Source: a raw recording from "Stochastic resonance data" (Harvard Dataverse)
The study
The authors record isolated rabbit sinoatrial node (heart pacemaker) cells under perforated-patch current clamp, inject sine-wave or noise currents of different amplitudes, and examine the role of stochastic resonance (noise helping a system respond to weak signals).

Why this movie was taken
It is one of forty recordings, some possibly repeats on one cell, each with its first 10 s as baseline; it was not chosen for what it shows and may be uneventful. No stimulus at 0-10 s (frames 1-250); 25 pA white-noise current through the pipette at 10-20 s (frames 251-500), timing from the protocol and consistent with the voltage trace, which is not shown. No drug is listed. Top: calcium indicator fluorescence (dye not recorded), grey, fixed contrast. Bottom: same field as smoothed dF/F, black 0 to white 0.69, relative to each pixel's slowly varying 25th percentile; movement or focus shifts also show here. 500 frames, 40 ms each, each averaging 16 camera frames (400 per second, inferred), binned 2x2, so faster events are blurred. Pixel size unknown. Other cells or debris may be in view; straight horizontal steps or fine grids are probably camera artefacts. The stack may have been filtered in time.

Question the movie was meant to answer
Does the cell's calcium activity differ, in timing, size or place, between baseline and noise current, or not?

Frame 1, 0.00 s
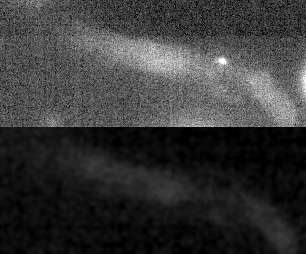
This elongated cell is a pacemaker cell from the rabbit sinoatrial node, isolated and held in perforated patch, which leaves its cytosol largely intact. In such cells, known work describes two coupled oscillators. During diastole, HCN channels and other membrane currents depolarise the cell while ryanodine receptors release small, local puffs of calcium from the sarcoplasmic reticulum. Sodium-calcium exchange turns that calcium into inward current, helping the membrane reach threshold; L-type channels then fire the action potential and trigger a cell-wide calcium transient, which SERCA and the exchanger clear. The experiment asks whether 25 pA of noise current, from 10 s, changes this activity.

For now the cell is unstimulated. Its calcium is modestly and diffusely above its own low reference: dF/F is faintly raised along the thick body and in the bent segment beyond the narrow, dim stretch, with no discrete release site standing out. That fits the tail or onset of a global transient, or an elevated diastolic level; one frame cannot separate these. The two segments are probably one curved cell, though two abutting cells are possible. The intense spot beside the narrow stretch has no matching dF/F, so it is probably static dye or debris rather than a calcium spark.

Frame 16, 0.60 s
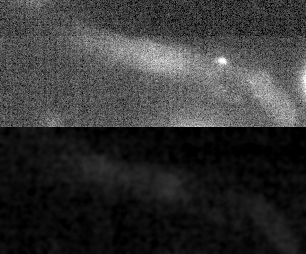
The unstimulated cell fires one spontaneous beat, going through a full calcium cycle. The faint glow at the start was the tail of an earlier transient: it decays to reference by 0.20 s. At 0.32 s calcium rises in two patches of the thick body while the rest stays low, probably late diastolic ryanodine receptor release, although the first moments of the triggered transient could look similar at 40 ms per frame. By 0.40 s the whole cell is lit, including the bent segment and a thin side process, as expected when an action potential opens L-type channels everywhere. This near-synchrony favours one cell, or tightly coupled ones.

An oval in the thick body lags at the peak, then stays slightly raised at 0.60 s; this is probably the nucleus, which calcium enters and leaves by diffusion. SERCA and sodium-calcium exchange presumably drive the rapid clearance. The similar tails at 0 and 0.60 s suggest a cycle just under 0.6 s.

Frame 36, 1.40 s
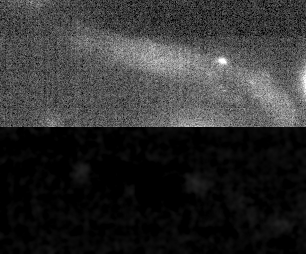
The cell completes a second spontaneous beat about 0.56 s after the first, and by 1.40 s it is late in the next diastole. Dim calcium patches appear at 0.88 s, the whole cell is lit by 0.96 s and still bright at 1.04 s, then calcium falls steeply by 1.12 s and reaches reference by about 1.24–1.32 s. Each stage matches the first beat, so the unstimulated clock looks regular so far.

The oval again lags at 0.96 s, fills by 1.04 s and stays slightly higher at 1.16 s, supporting the nucleus reading.

At 1.40 s faint patches light up near the far end of the thick body and toward the narrow stretch, with no global rise yet. If real, they are probably diastolic ryanodine receptor releases, favouring that reading of the earlier patches. The site toward the narrow stretch was also active at 0.88 s, whereas the other is new, hinting that release sites vary between beats.

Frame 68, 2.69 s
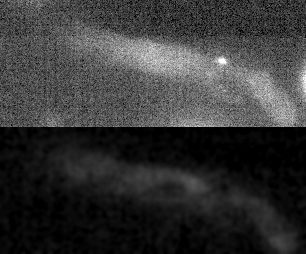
The unstimulated pacemaker cell fires two more full beats and is starting a third, each preceded by local calcium release. The faint sites at 1.40 s were real: by 1.44 s a strong patch lights on the far-end side of the oval with weaker release toward the narrow stretch, and the whole-cell transient peaks at 1.56 s. In the next diastole a small site near the narrow stretch lights at 1.96 s and another in the bent segment at 2.04 s, before release concentrates in one patch midway along the thick body at 2.08 s and the whole cell lights by 2.16 s. Clearance is steep by 2.24 s and complete by about 2.40 s, as expected if SERCA and sodium-calcium exchange work together.

At 2.65 s a compact patch lights beside the oval with smaller sites in the bent segment. By 2.69 s that patch has dimmed and calcium rises weakly along both segments, probably the foot of the triggered transient, while the oval stays darker, fitting a nucleus that fills late. Focal release therefore recurs every beat from changing sites, probably different ryanodine receptor clusters. The cycles last 0.56, 0.60 and 0.60 s.

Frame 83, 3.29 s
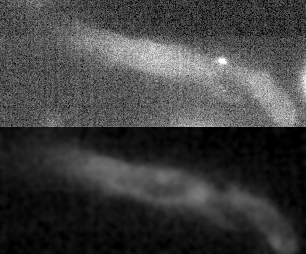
The unstimulated cell completes the beat it had begun and launches another. The weak rise at 2.69 s was the foot of a triggered transient: calcium peaks in both segments and the side process at 2.73–2.77 s, is already falling at 2.81 s, drops steeply by 2.89 s and is back at reference by 3.09 s. The oval keeps the last trace of signal from 2.97 to about 3.05 s. In ventricular myocytes, nuclear calcium likewise rises late and decays slowly because it passes through nuclear pores [PMC6373492], so the oval is probably the nucleus.

At 3.21 s two local patches appear on opposite sides of the oval while most of the cell stays at reference. By 3.25 s they have weakened and release glows further out on both sides; by 3.29 s the whole cell is rising, with the oval again lagging. This favours diastolic ryanodine receptor release, either spreading outward or firing at separate sites, whose exchanger current probably helps depolarisation. Without voltage, its lead over the action potential is unproven. The cycle is about 0.58 s, keeping the baseline rhythm.

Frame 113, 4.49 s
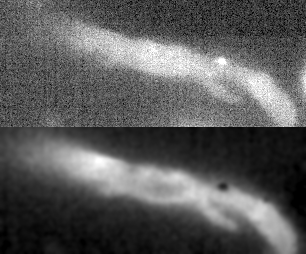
The unstimulated cell completes two beats and fires a third, and its late diastole gives good evidence for local release before the global transient. The transient rising at 3.29 s peaks at 3.33 s and clears by about 3.61 s. At 3.77–3.81 s calcium patches flank the dark oval, and by 3.85 s the brightest sites lie further out on both sides, as if release were moving away from the nucleus. Calcium peaks throughout at 3.93 s, falls steeply through 4.05 s, and the oval holds the last trace at 4.13–4.17 s, fitting slow nuclear emptying.

After a quiet moment at 4.25 s, a small patch lights near the narrow stretch at 4.33 s, with a fainter one in the bent segment. At 4.37 s weak release appears on the opposite side of the oval instead, and by 4.41 s it is a large patch midway along the thick body while most of the cell stays at reference. Because the first patches fade before the whole cell lights at 4.49 s, they are probably diastolic ryanodine receptor releases. Whether their exchanger current hastens threshold cannot be shown here.

The two transients are equally strong, and the cycles last 0.58 and 0.60 s.

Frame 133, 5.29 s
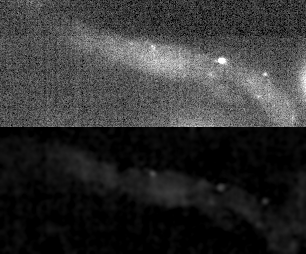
The unstimulated cell completes one more cycle, and this time its late-diastolic release moves. After clearance is almost complete by 4.69 s and the cell stays quiet to 4.85 s, calcium rises at 4.93 s in several patches beside the oval. By 4.97 s these have become one broader patch. At 5.05 s both segments rise weakly, but the strongest calcium now lies further toward the far end, and part of the earlier patch has dimmed. This suggests neighbouring ryanodine receptor clusters recruiting each other by calcium-induced release, with the first sites becoming depleted or refractory. The action potential then probably triggers the global transient seen at 5.13 s. The oval is dark at 5.05 s and nearly filled by 5.13 s, again fitting a nucleus.

Several sharp points appear around 4.93 s and persist while the transient decays, so they are more likely a focus shift than sparks. The cycle remains near 0.6 s.

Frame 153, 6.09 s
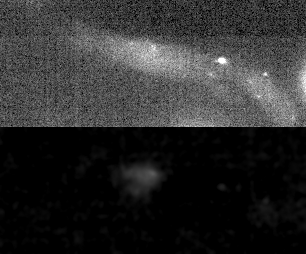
The unstimulated cell completes another full beat, and again shows local calcium release well before the global transient. At 5.49 s a patch lights beside the oval while the rest stays at reference. By 5.57 s that patch has gone dark and another has lit toward the far end, with only a weak, patchy rise elsewhere. This repeats the direction of the previous cycle, so release is probably spreading between ryanodine receptor clusters and leaving the first ones refractory, though two independent sites are possible. The lead of about 0.16 s over the whole-cell rise at 5.65 s makes the first patch unlikely to be part of the triggered transient.

Calcium is high throughout by 5.73 s, falls steeply by 5.85 s and is at reference by 6.01 s; the oval fills late and empties last. At 6.09 s a broader patch appears near the same site. Both patches follow a bright transient by about 0.36 s, which would fit store refilling and receptor recovery setting the delay. The cycle remains near 0.6 s.

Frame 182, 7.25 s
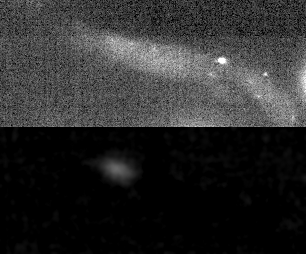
The unstimulated pacemaker cell fires two more beats and enters the next diastole, again with local calcium release before each global transient. The patch seen at 6.09 s breaks up by 6.13–6.17 s as weaker sites light around the oval, and patches flank the oval by 6.21 s. The whole-cell transient then peaks at 6.29 s, one of the strongest so far, and the oval keeps its last trace until about 6.57 s.

The cell is quiet at 6.65 s. At 6.73 s a distinct patch lights on the far-end side of the oval, with weaker sites nearer the oval and in the bent segment. By 6.81 s both segments are rising, but calcium is strongest at the far end and along one edge of the thick body, while the first patch no longer stands out. This fits recruitment of neighbouring ryanodine receptor clusters, though uneven triggered release could add to it. Calcium peaks at 6.85 s, falls steeply by 6.97 s and is at reference by 7.17 s; the oval fills and empties last.

At 7.25 s a single patch appears further toward the far end than those at 6.09 and 6.73 s, so the starting site varies. It comes about 0.4 s after the peak, fitting a recovery delay. The cycles last 0.58 and 0.59 s.

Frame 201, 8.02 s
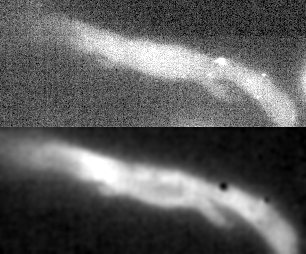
The unstimulated pacemaker cell fires two beats, each preceded by local release but differing in strength. The patch seen at 7.25 s has faded by 7.29 s, when a new one lights across the oval toward the narrow stretch with weaker calcium toward the far end; by 7.33–7.37 s release surrounds the oval and the whole cell begins to rise. A jump this far within one frame suggests separate ryanodine receptor clusters more than a spreading wave, although some spread out of focus remains possible.

The whole-cell transient at 7.41–7.45 s is the weakest so far, perhaps because diastolic release had already drawn on the stores, although 40 ms sampling also blurs peaks. Calcium is declining by 7.49 s and at reference by 7.66 s. At 7.82 s a bright compact patch lights on the far-end side of the oval; it has gone by 7.86 s, leaving weak scattered sites at 7.90–7.94 s. By 8.02 s the whole cell is bright, most intensely toward the far end, making this one of the strongest transients. Visible local release therefore precedes both a weak and a strong transient, so its presence does not set transient size. The oval again fills late, and the cycles last 0.57 s.

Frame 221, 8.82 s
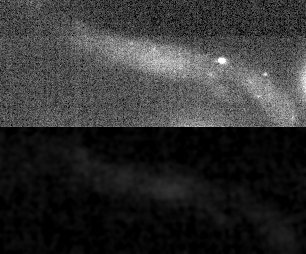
The unstimulated pacemaker cell completes another beat, preceded by local release that starts weak and scattered and then strengthens. After the bright transient is almost cleared by 8.22 s and the cell goes quiet at 8.30 s, a small patch lights beside the oval at 8.46 s. By 8.50 s it has weakened, and others appear toward the far end and in the bent segment. At 8.54 s strong patches flank the dark oval, with a weaker glow toward the far end. Sites this far apart lighting together are probably ryanodine receptor clusters firing independently as they recover; local spread near the oval remains possible.

By 8.58 s the whole cell is rising, strongest between the oval and the far end, probably triggered release on top of local release. The transient peaks at 8.62 s, about as strong as at 8.02 s, and is already falling at 8.66 s. The oval region again holds the last trace at 8.82 s. This cycle lasts 0.62 s, the longest so far, yet still close to the others, so the unstimulated clock varies by only a few hundredths of a second.

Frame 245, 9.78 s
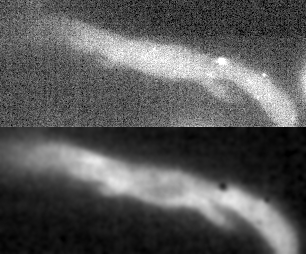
The unstimulated cell completes one beat and fires another, again with local calcium release first. Calcium is high everywhere except the oval at 9.18 s, falls steeply by 9.26 s as the oval catches up, and leaves only a trace in the oval region at 9.42 s. After a quiet stretch through 9.54 s, two small patches appear on the far-end side of the oval at 9.62 s.

By 9.70 s calcium rises along the thick body, strongest between those sites, while the bent segment barely responds; both are bright by 9.78 s. An action potential should cross a cell this size in far less than a frame, so the thick body's lead probably reflects diastolic release spreading between ryanodine receptor clusters, or triggered release boosted where clusters were already active. Delayed coupling between two cells is less likely but possible.

The oval is fuller at 9.78 than at 9.18 s, so the cycle is again slightly under 0.6 s. Against the coming noise current, the baseline is therefore a steady rhythm with variable release sites.

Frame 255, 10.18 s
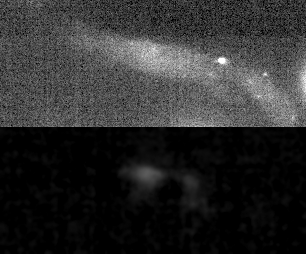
The cell clears its last baseline beat and then, about 0.18 s into the noise current, starts local calcium release much as it did unstimulated. Calcium falls steeply by 9.86 s and is almost at reference by 9.98 s, with a last trace near the oval, so most clearance was over before the current began at 10 s and says nothing about it. The cell is quiet at 10.06 s.

By 10.18 s a distinct patch lights on the far-end side of the oval, with a weaker one on the side toward the narrow stretch, perhaps preceded there by a speck close to noise at 10.10 s. The oval itself stays dark, as expected of a nucleus. The pair resembles the 3.21 s release, and its delay of about 0.4 s after a bright transient lies within the baseline range. These are probably recovering ryanodine receptor clusters. Current-driven depolarisation could open some L-type channels and assist them, but one ordinary-looking release cannot show that; the next whole-cell transient, due near 10.3 s on the old rhythm, is the first timing test.

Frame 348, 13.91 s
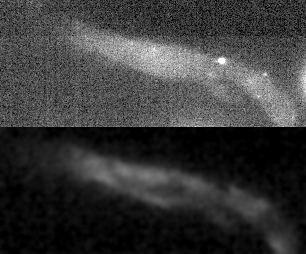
Under noise current the cell keeps its cycle of local release, whole-cell transient and clearance, but its rhythm soon loosens. The first beat passes the timing test: the patch at 10.18 s moves toward the far end by 10.26 s and the transient follows, peaking at 10.34 s after a baseline-length cycle of about 0.58 s. In the next diastole, release from 10.74 s grows for about 0.16 s, creeping from the far-end side of the oval along its borders toward the narrow stretch, which fits relayed ryanodine receptor release. The bent segment stays low until a weak whole-cell transient at 10.98 s ends a 0.63 s cycle.

Further transients peak at 11.54, 12.10, 12.75 and 13.31 s, after cycles of 0.58, 0.54, 0.66 and 0.55 s, and the one at 12.75 s is again weak. At baseline all cycles lay between 0.56 and 0.62 s. The six cycles to 13.31 s still average 0.59 s, so the beats first become less regular rather than slower.

Before the last beat, release is faint: small sites light near the far end at 13.67 s and on either side of the oval by 13.75 s. The whole cell rises only at 13.91 s, after 0.67 s. Noise current could push threshold earlier or later, but spontaneous variation remains possible.

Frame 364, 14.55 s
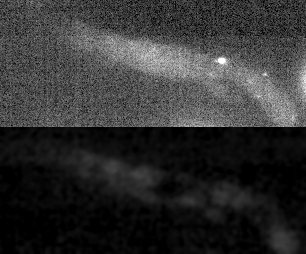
Under noise current the cell finishes one beat and starts another, and for a second cycle in a row it takes longer than at baseline. Calcium peaks throughout at 13.95 s, is falling with the oval level with its surroundings by 14.03 s, and by 14.23 s leaves only faint traces near the oval and far end. Clearance by SERCA and the exchanger therefore looks unchanged.

A compact patch lights on the far-end side of the oval at 14.35 s. By 14.43 s it is dark, and others glow near the narrow stretch and in the bent segment, probably separate ryanodine receptor clusters. At 14.51 s a compact patch lights again on the far-end side, closer to the oval than the first. By 14.55 s both segments rise weakly, probably the foot of the triggered transient.

The cycle lasts about 0.65 s, after 0.67 s for the one before. Local release starts on time, about 0.4 s after the peak, but the whole-cell rise trails it by about 0.2 s, against roughly 0.05–0.17 s at baseline, despite repeated release in between. The delay therefore probably lies in reaching threshold. Noise current or spontaneous variation could explain it.

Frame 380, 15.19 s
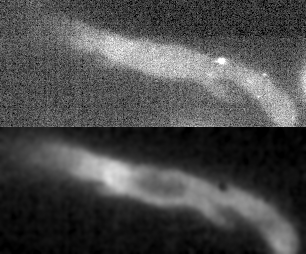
Under noise current the cell finishes one beat and starts another, and this cycle returns to the baseline range. The weak rise at 14.55 s was the foot of the triggered transient: calcium is high throughout at 14.59–14.63 s and already falling at 14.67 s, with the oval filled. It leaves only a trace in the oval at 14.87 s, so clearance and slow nuclear emptying look unchanged.

After a quiet moment at 14.99 s, a patch lights on the far-end side of the oval at 15.03–15.07 s, with fainter release along one edge toward the narrow stretch. It is almost gone by 15.11 s, and weaker sites appear on both sides of the oval at 15.15 s. By 15.19 s the whole cell is bright, but most intensely just beyond the first patch. This could reflect outward recruitment of ryanodine receptor clusters, or clusters that had not yet released and so still held full stores.

The oval is still dark, as expected early in a transient. The cycle lasts about 0.61 s, so the earlier lengthening was not sustained; noise current or spontaneous beat-to-beat variation could explain it.

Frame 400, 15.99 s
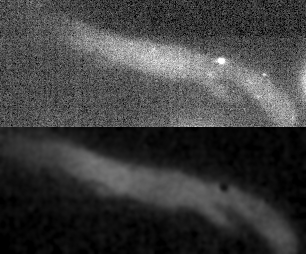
Under noise current the cell completes another beat, after its longest cycle so far. Calcium is nearly cleared by 15.39 s and back at reference by 15.51 s. After a quiet moment, two neighbouring patches light at 15.63 s, the stronger on the far-end border of the oval. By 15.71 s that site is almost dark and a weaker patch glows on the side toward the narrow stretch, fading by 15.75 s. Release then returns along one border of the oval at 15.79 s. This could be release relayed around the nucleus or independent ryanodine receptor clusters; either way it stays local.

Only weak calcium surrounds the oval at 15.83 s, before the bright whole-cell transient at 15.91 s, already falling by 15.99 s. The cycle lasts about 0.7 s, beyond every baseline cycle (0.56–0.62 s). Local release again starts on time but leads the global rise by about 0.25 s, supporting a delay in reaching threshold. Noise current may oppose diastolic depolarisation, or poorly recruiting release may supply too little exchanger current. With long and normal cycles now mixed, rhythm looks more variable than at baseline, but few cycles are sampled.

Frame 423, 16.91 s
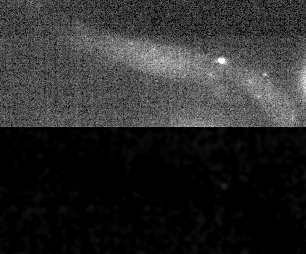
Under noise current the cell fires another beat, and after the long cycle this one is short, about 0.56 s judging by how closely calcium at 16.55 s matches the declining phase at 15.99 s. Diastole is still quiet at 16.31 s. By 16.39 s a patch has lit on the far-end side of the oval, with weaker release around it and a faint rise in the bent segment. By 16.47 s the whole cell is intensely bright, strongest just beyond that patch, with the oval lagging. The broad rise is probably ryanodine receptor clusters recruiting neighbours, though it may include the foot of the triggered transient.

Release starts no earlier than at baseline, yet the global rise follows within about 0.08 s, so this cycle probably shortened through faster arrival at threshold. Noise could push threshold either way, but spontaneous variation remains possible.

Clearance looks unchanged, with the oval holding the last trace at 16.75 s. At 16.91 s, about 0.44 s after the bright transient, no site is active: release is slightly later than the usual 0.36–0.4 s, unless a brief event was missed.

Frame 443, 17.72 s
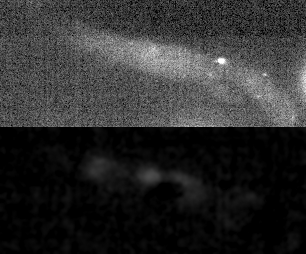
Under noise current the cell fires another beat, then runs late in the next cycle. Small sites light on the narrow-stretch side of the oval from 16.95 s and toward the far end by 17.03 s, and calcium is high throughout at 17.11–17.15 s, after a 0.65 s cycle. It falls steeply through 17.27 s and is at reference by 17.47 s, the oval emptying last, so clearance again looks unchanged.

Apart from a faint speck near the far end at 17.52 s, the cell stays quiet until a compact patch lights between the oval and far end at 17.64 s, about 0.5 s after the peak, slightly late. By 17.68 s this patch has widened toward the far end, while a second lights across the oval, too far away to be a simple extension of the first. By 17.72 s the first has moved further toward the far end and dimmed, and a new patch and arc border the oval. Ryanodine receptor clusters are probably both recruiting neighbours and firing independently, leaving earlier sites refractory.

At 17.72 s, about 0.64 s after the last upstroke, no global transient has developed, so this cycle already exceeds every baseline one. Slower store refilling or receptor recovery may contribute; noise current's role remains unproven.

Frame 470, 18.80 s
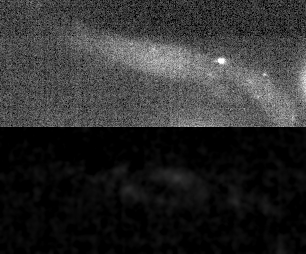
Under noise current the cell fires two beats, one after a long cycle and one after the shortest of the recording so far, then starts the next diastole on time but with weak release. The delayed transient begins at 17.76 s with the oval dark and peaks at 17.80 s, after a cycle of 0.68 s. All calcium is at reference at 18.20 s. At 18.24 s a patch lights on the far-end side of the oval, and by 18.28 s stronger release lies further out, with fainter signal reaching the oval's borders and a separate site in the bent segment. The whole cell is intensely bright by 18.36 s, so threshold came within about 0.08 s of visible, multi-site release, and this cycle lasts only 0.54 s. The oval is only slightly darker, then holds the last trace at 18.56 s; clearance looks unchanged.

A long cycle was thus followed by a short one, outside the baseline range on either side, so the beat-to-beat spread is wide under noise.

At 18.72 s, 0.36 s after the bright phase, two faint sites appear. By 18.80 s they have dimmed and weak patches border the oval, probably scattered ryanodine receptor clusters rather than strong recruitment. Whether threshold follows late, as after weak release at 15.71 s, remains open.

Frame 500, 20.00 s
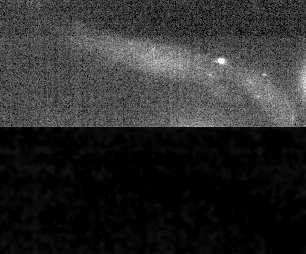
Under noise current the cell fires its last two full beats of the recording. The weak release at 18.80 s stays patchy, flaring at the oval's border at 18.88 s, before the whole cell lights at 18.96 s and peaks at 19.00 s. The global rise thus trails the first faint release by about 0.2 s, in a cycle of 0.64 s. In the next diastole, ryanodine receptor clusters release calcium along the oval's borders at 19.44–19.48 s. By 19.56 s these are dark and patches glow toward the far end, probably through relayed release with refractory clusters behind, although independent sites are possible. By 19.64 s the whole cell is bright, strongest just beyond the lagging oval, after a 0.67 s cycle. Calcium falls steeply by 19.72 s and the oval empties last; the cell is quiet at 20.00 s.

From 13.31 s the cycles average 0.64 s, against 0.58 s at baseline, and under noise their spread is about three times larger. Release sites, transient strength and clearance are similar. The difference is therefore mainly timing, but one trial with no recovery period cannot separate noise current from drift.

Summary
This rabbit pacemaker cell fires spontaneously throughout. In late diastole, ryanodine receptor clusters probably release small calcium patches before every beat, seen clearly at 2.65, 4.41, 7.25, 7.82 and 15.07 s. A whole-cell transient follows, presumably when an action potential opens L-type channels and triggers global release. In related work on rabbit pacemaker cells, sodium-calcium exchange converts local release into depolarising current [PMC3695077]; without voltage, this movie cannot test that link. Calcium then falls steeply, with a decay constant of about 0.06 s in both periods, presumably through SERCA and the exchanger.

The cell fires 17 beats before 10 s and 16 afterwards. Baseline cycles average 0.58 s, ranging 0.56–0.62 s. Under noise current the next beat comes on schedule at 10.34 s. The following cycles to 13.31 s still average 0.59 s but range 0.54–0.66 s; from then to 19.64 s they average 0.64 s and range 0.54–0.71 s.

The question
The movie answers partly. Calcium timing differs: the spread of cycle lengths rises about threefold (standard deviation 0.017 to 0.055 s), with long cycles ending near 15.91 and 17.80 s and short ones near 16.47 and 18.36 s. Irregularity begins with the second beat under noise, at 10.98 s, whereas slowing is less secure and appears only after 13.31 s. Local release starts after a similar delay in both periods; cycle length under noise follows mainly the wait from first visible release to the global rise.

No consistent change in size or place is evident. Mean transient peaks match (dF/F 0.43), weak beats occur in both periods (7.41, 9.22, 10.98, 12.75 s), and release occurs around the oval, toward the far end and in the bent segment in both. Two other recordings at the same noise amplitude also become less regular (variation 3.0 to 5.6% and 3.5 to 6.3%), which makes drift a less likely explanation. Still, one trial, no recovery period, 40 ms sampling and a lasting focus shift from about 4.9 s mean it cannot be excluded.

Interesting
1. Release sites shift between frames, with earlier sites dimming (4.93–5.05, 10.18–10.26, 10.74–10.90, 19.48–19.56 s). Clusters may recruit neighbours and become refractory. I am moderately confident; jumps across the oval at 7.29 and 17.68 s suggest independent sites too. Fast confocal imaging could resolve continuous spread, and low-dose ryanodine could test the receptors' role.

2. Wider early release goes with a quicker global rise in both periods (rank correlation about −0.5 to −0.7): weak release precedes a late rise at 15.63–15.91 s, stronger release a prompt one at 16.39–16.47 and 18.28–18.36 s. Recruitment may help set the time to threshold, or membrane depolarisation may drive both. Confidence is low to moderate, because in short waits the foot of the transient may count as release. Aligning voltage with release across many beats, then replaying identical noise with release buffered or exchange inhibited, would test this.

3. The oval fills late and empties slowly across beats (decay about 0.09 s, against 0.065 s just around it). Ventricular nuclei show the same delay, attributed largely to diffusion through nuclear pores [PMC6373492]. I am confident about the lag, fairly confident about identity. A nuclear stain and nucleus-targeted indicator could test this, and whether irregular beating changes nuclear calcium.

